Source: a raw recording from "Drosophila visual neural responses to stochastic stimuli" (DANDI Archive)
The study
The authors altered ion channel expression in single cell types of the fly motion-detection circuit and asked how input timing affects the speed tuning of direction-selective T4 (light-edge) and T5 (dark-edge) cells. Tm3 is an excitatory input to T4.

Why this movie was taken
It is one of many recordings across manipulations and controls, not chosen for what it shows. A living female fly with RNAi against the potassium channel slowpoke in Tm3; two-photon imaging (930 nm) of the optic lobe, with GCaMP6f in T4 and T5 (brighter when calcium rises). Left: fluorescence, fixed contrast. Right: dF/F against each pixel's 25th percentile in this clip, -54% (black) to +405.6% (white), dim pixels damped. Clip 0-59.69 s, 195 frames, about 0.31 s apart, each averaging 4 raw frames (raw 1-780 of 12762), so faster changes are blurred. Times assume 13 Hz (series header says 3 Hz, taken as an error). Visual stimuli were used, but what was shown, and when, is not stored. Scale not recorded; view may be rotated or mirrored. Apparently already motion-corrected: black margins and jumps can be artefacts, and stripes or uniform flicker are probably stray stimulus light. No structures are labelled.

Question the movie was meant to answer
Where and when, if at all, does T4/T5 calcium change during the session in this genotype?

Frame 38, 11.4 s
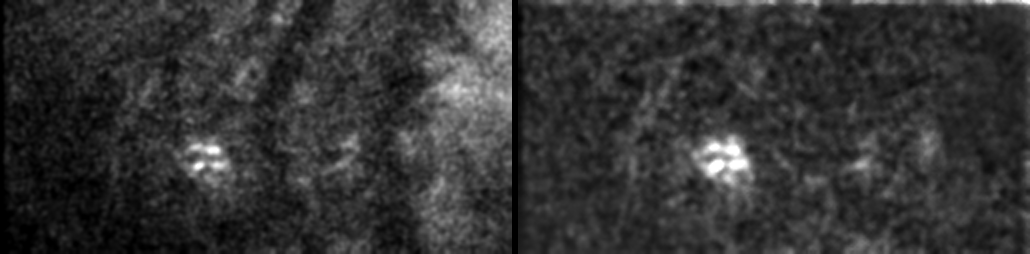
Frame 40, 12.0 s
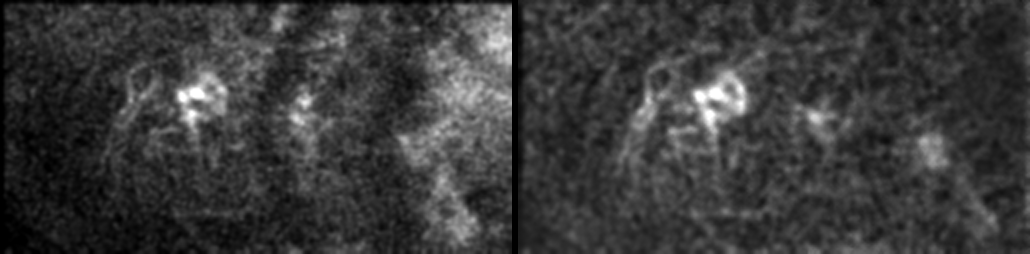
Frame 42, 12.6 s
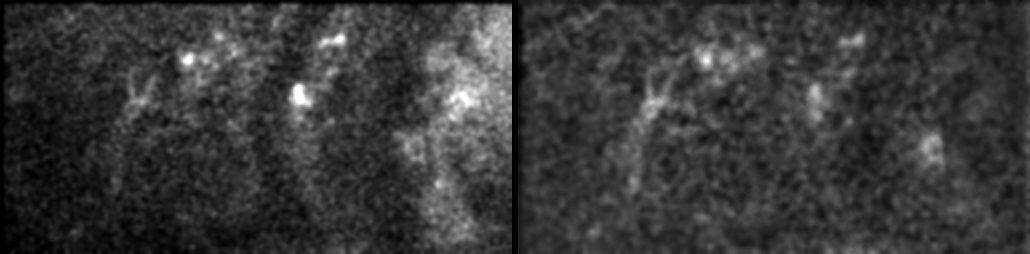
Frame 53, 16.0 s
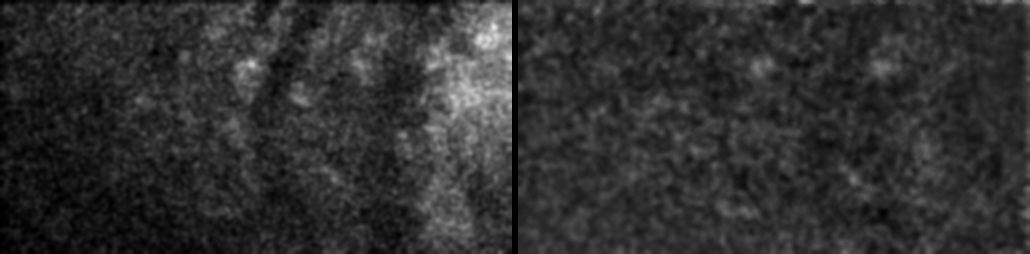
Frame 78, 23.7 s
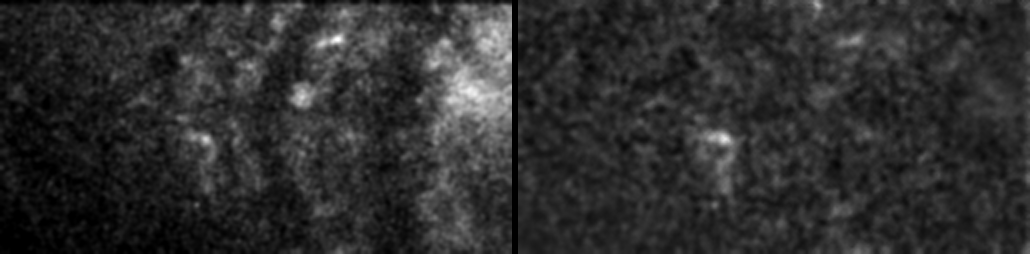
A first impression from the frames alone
Each brightening run seems to be repeated along the same path about 12 s later by a darkening run. Seen: calcium moves through the dim neuropil away from the lower edge at 10.2-12.3 s (background rising) and takes much the same path and sense at 23.1-24.3 s (background falling). Calcium then runs toward the lower edge beside the narrow gap at 33.5-34.8 s (rising) and again at 45.2-47.4 s (falling). Clear landmarks are about 12 s apart: four-lobed cluster at 11.4 s and hooked neurite at 23.4-23.7 s; cross-gap run at 33.8 s and loop with ring-like patch at 45.8-46.2 s. Known: T4 prefers light edges and T5 dark edges, and both send terminals to the same direction-specific layers. Inference: bouts 1-2 may be a light then dark edge in one direction, and bouts 3-4 the same pair in another. Neighbouring T4 and T5 terminals of one preferred direction would then be seen in turn, giving a functional layer map without the stimulus log. My notes paired bouts at 24 and 48 s and did not state this 12 s pairing.

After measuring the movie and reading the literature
Light then dark edges retrace one retinotopic path
In the fly's motion-detecting tissue, both waves of activity seen as the scene brightened were followed about 12 seconds later, as it darkened, by a weaker wave in the same sense, and the second pair ran opposite to the first, as expected if a light edge and then a dark edge swept one way and then the reverse way.

What could not be tested comes first: there is no stimulus log, no anatomical label, and only one presentation of each light-dark pair, so the first reader's own refuting test over many cycles could not be run.

The proposal was that each run of activity during brightening is repeated along the same path about 12 s later during darkening. For the travelling fronts it holds in sense and timing for 2 of 2 pairs, and closely in path for one.

Background light rises near 8, 32 and 56 s and falls near 20 and 44 s. In the dim neuropil a spot moves away from the lower edge at 10.8-12.3 s; at 22.8-24.3 s a weaker one passes the same places within about 15 pixels, 12.0 s later. Sampled at all lags, the first track matches at 12.0-12.3 s and again at 48.0 s, when the next light bout begins; a 40-pixel shift removes the match. The third and fourth bouts both run toward the lower edge, about 12.3 s apart, but favour different sides of the gap.

Five other flies share the schedule. Across six flies, order within light-dark pairs is positively correlated in 12 of 12 tests, though only 5 beat a spatial null. Order is reversed between the light bouts in 5 of 6 flies, and from the first dark to the second light bout in 5 of 5 testable flies. A lag of 12.0-12.3 s is the best match in 9 of 12 tests, or 8 if the whole field of this movie is used; failures are in the CT1-blocked fly and Mi4 control.

Results against this reading: whole-field latency in this movie (-0.17), recurrence slopes, the two dark bouts correlating positively (0.76), a light-only column and two stationary patches.

The simplest account is a light then a dark edge in one direction, then the same pair reversed. Sites match better within pairs than across directions in 5 of 6 flies, and the two directions use displaced bands in the three Tm3-Slo flies, as layers would; but the unmanipulated-label control fails the first test, and the light and dark bands of a pair are not fully aligned. That the bouts are T4 then T5, and the bands lobula plate layers, is inferred; a weaker dark response by the same cells is not excluded.

Averaging and baseline display cannot produce reversing, retracing fronts. The source paper could not be opened. The principle is established: T4 and T5 share directions and layers (PMC5582866), and light and dark edges are used to sort their terminals (PMC13211874). This is expected biology, useful for recovering a stimulus order, not a discovery.

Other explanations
(1) Full-field flashes every 12 s. For: whole-field brightness steps. Against: fronts take about 1.5-2 s to cross and reverse between pairs. About 3%.

(2) Stray light, drift or focus. For: stray light does follow the same schedule. Against: same path while light changes in opposite senses; motion SD 0.3 px; a 40 px shift abolishes the match. Under 1%.

(3) Recurrence of excitable sites. For: L1-L2 amplitude maps correlate nearly as well as L1-D1 in main (0.44 and 0.49). Against: order is kept within pairs, reversed between them. About 3% for the fronts; likely for the two stationary patches.

(4) One cell class answering both polarities (T4 crosstalk or rebound) rather than T4 then T5. For: D1 is a weaker copy on L1's track. Against: dark responses occur in all genotypes opened and T5 is expected to carry the sensor. About 20%; not separable here. It is compatible with the edge-pair account and rivals only the T4-then-T5 part.

(5) Spontaneous 12 s rhythm. Against: timing shared by six flies and locked to background light. Under 1%.

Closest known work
Nearest: PMC13211874 (opened). T4/T5 recordings began with full-contrast bright and dark edges in four directions (20 deg/s), used to classify pixels as ON or OFF and assign them to lobula plate layers A-D. Same: the functional-layer logic, two-photon, T4/T5. Differs: known stimulus, pseudorandom order, other genotypes; a front retracing its path was not seen in the passages read.

PMC5582866 (opened): T4 and T5 share the four cardinal directions and project by direction to four layers; ON and OFF edges gave direction selectivity of about 0.8; credits Maisak et al. 2013. Same principle, no path repeated at a fixed lag in the passages read.

PMC5047565 (opened): T4/T5 terminals active in direction-specific sublayers, with gratings, so no light/dark comparison.

PMC4496578 (not opened; abstract): T4 and T5 subtypes terminate one each in the four strata.

Left as new: only recovery of this recording's stimulus order from the pixels; no new biology.

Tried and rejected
Whole-field latency in wide windows gave L1-D1 rho -0.17 in main; narrowing time and space gave 0.67. The restriction was chosen after the first result, and without it 12 s ties with 8 s as best L1 lag, so the fixed-track scan carries the claim. That track was itself picked from the visible L1 front. Frame-recurrence slopes were negative within pairs in 10 of 11 computable cases, the exception CT1-TNT L1-D1 at 0.95; I judged them uninformative because sustained block patterns dominate the matrices, but they went against the reading. The 4 s template scan shows no match at 48 s in main (-0.03) because the clip ends before that bout completes, whereas the fixed track does (72.6). Shift-null P values are unstable, since each bout is one smooth gradient. Amplitude overlap alone does not prove pairing.

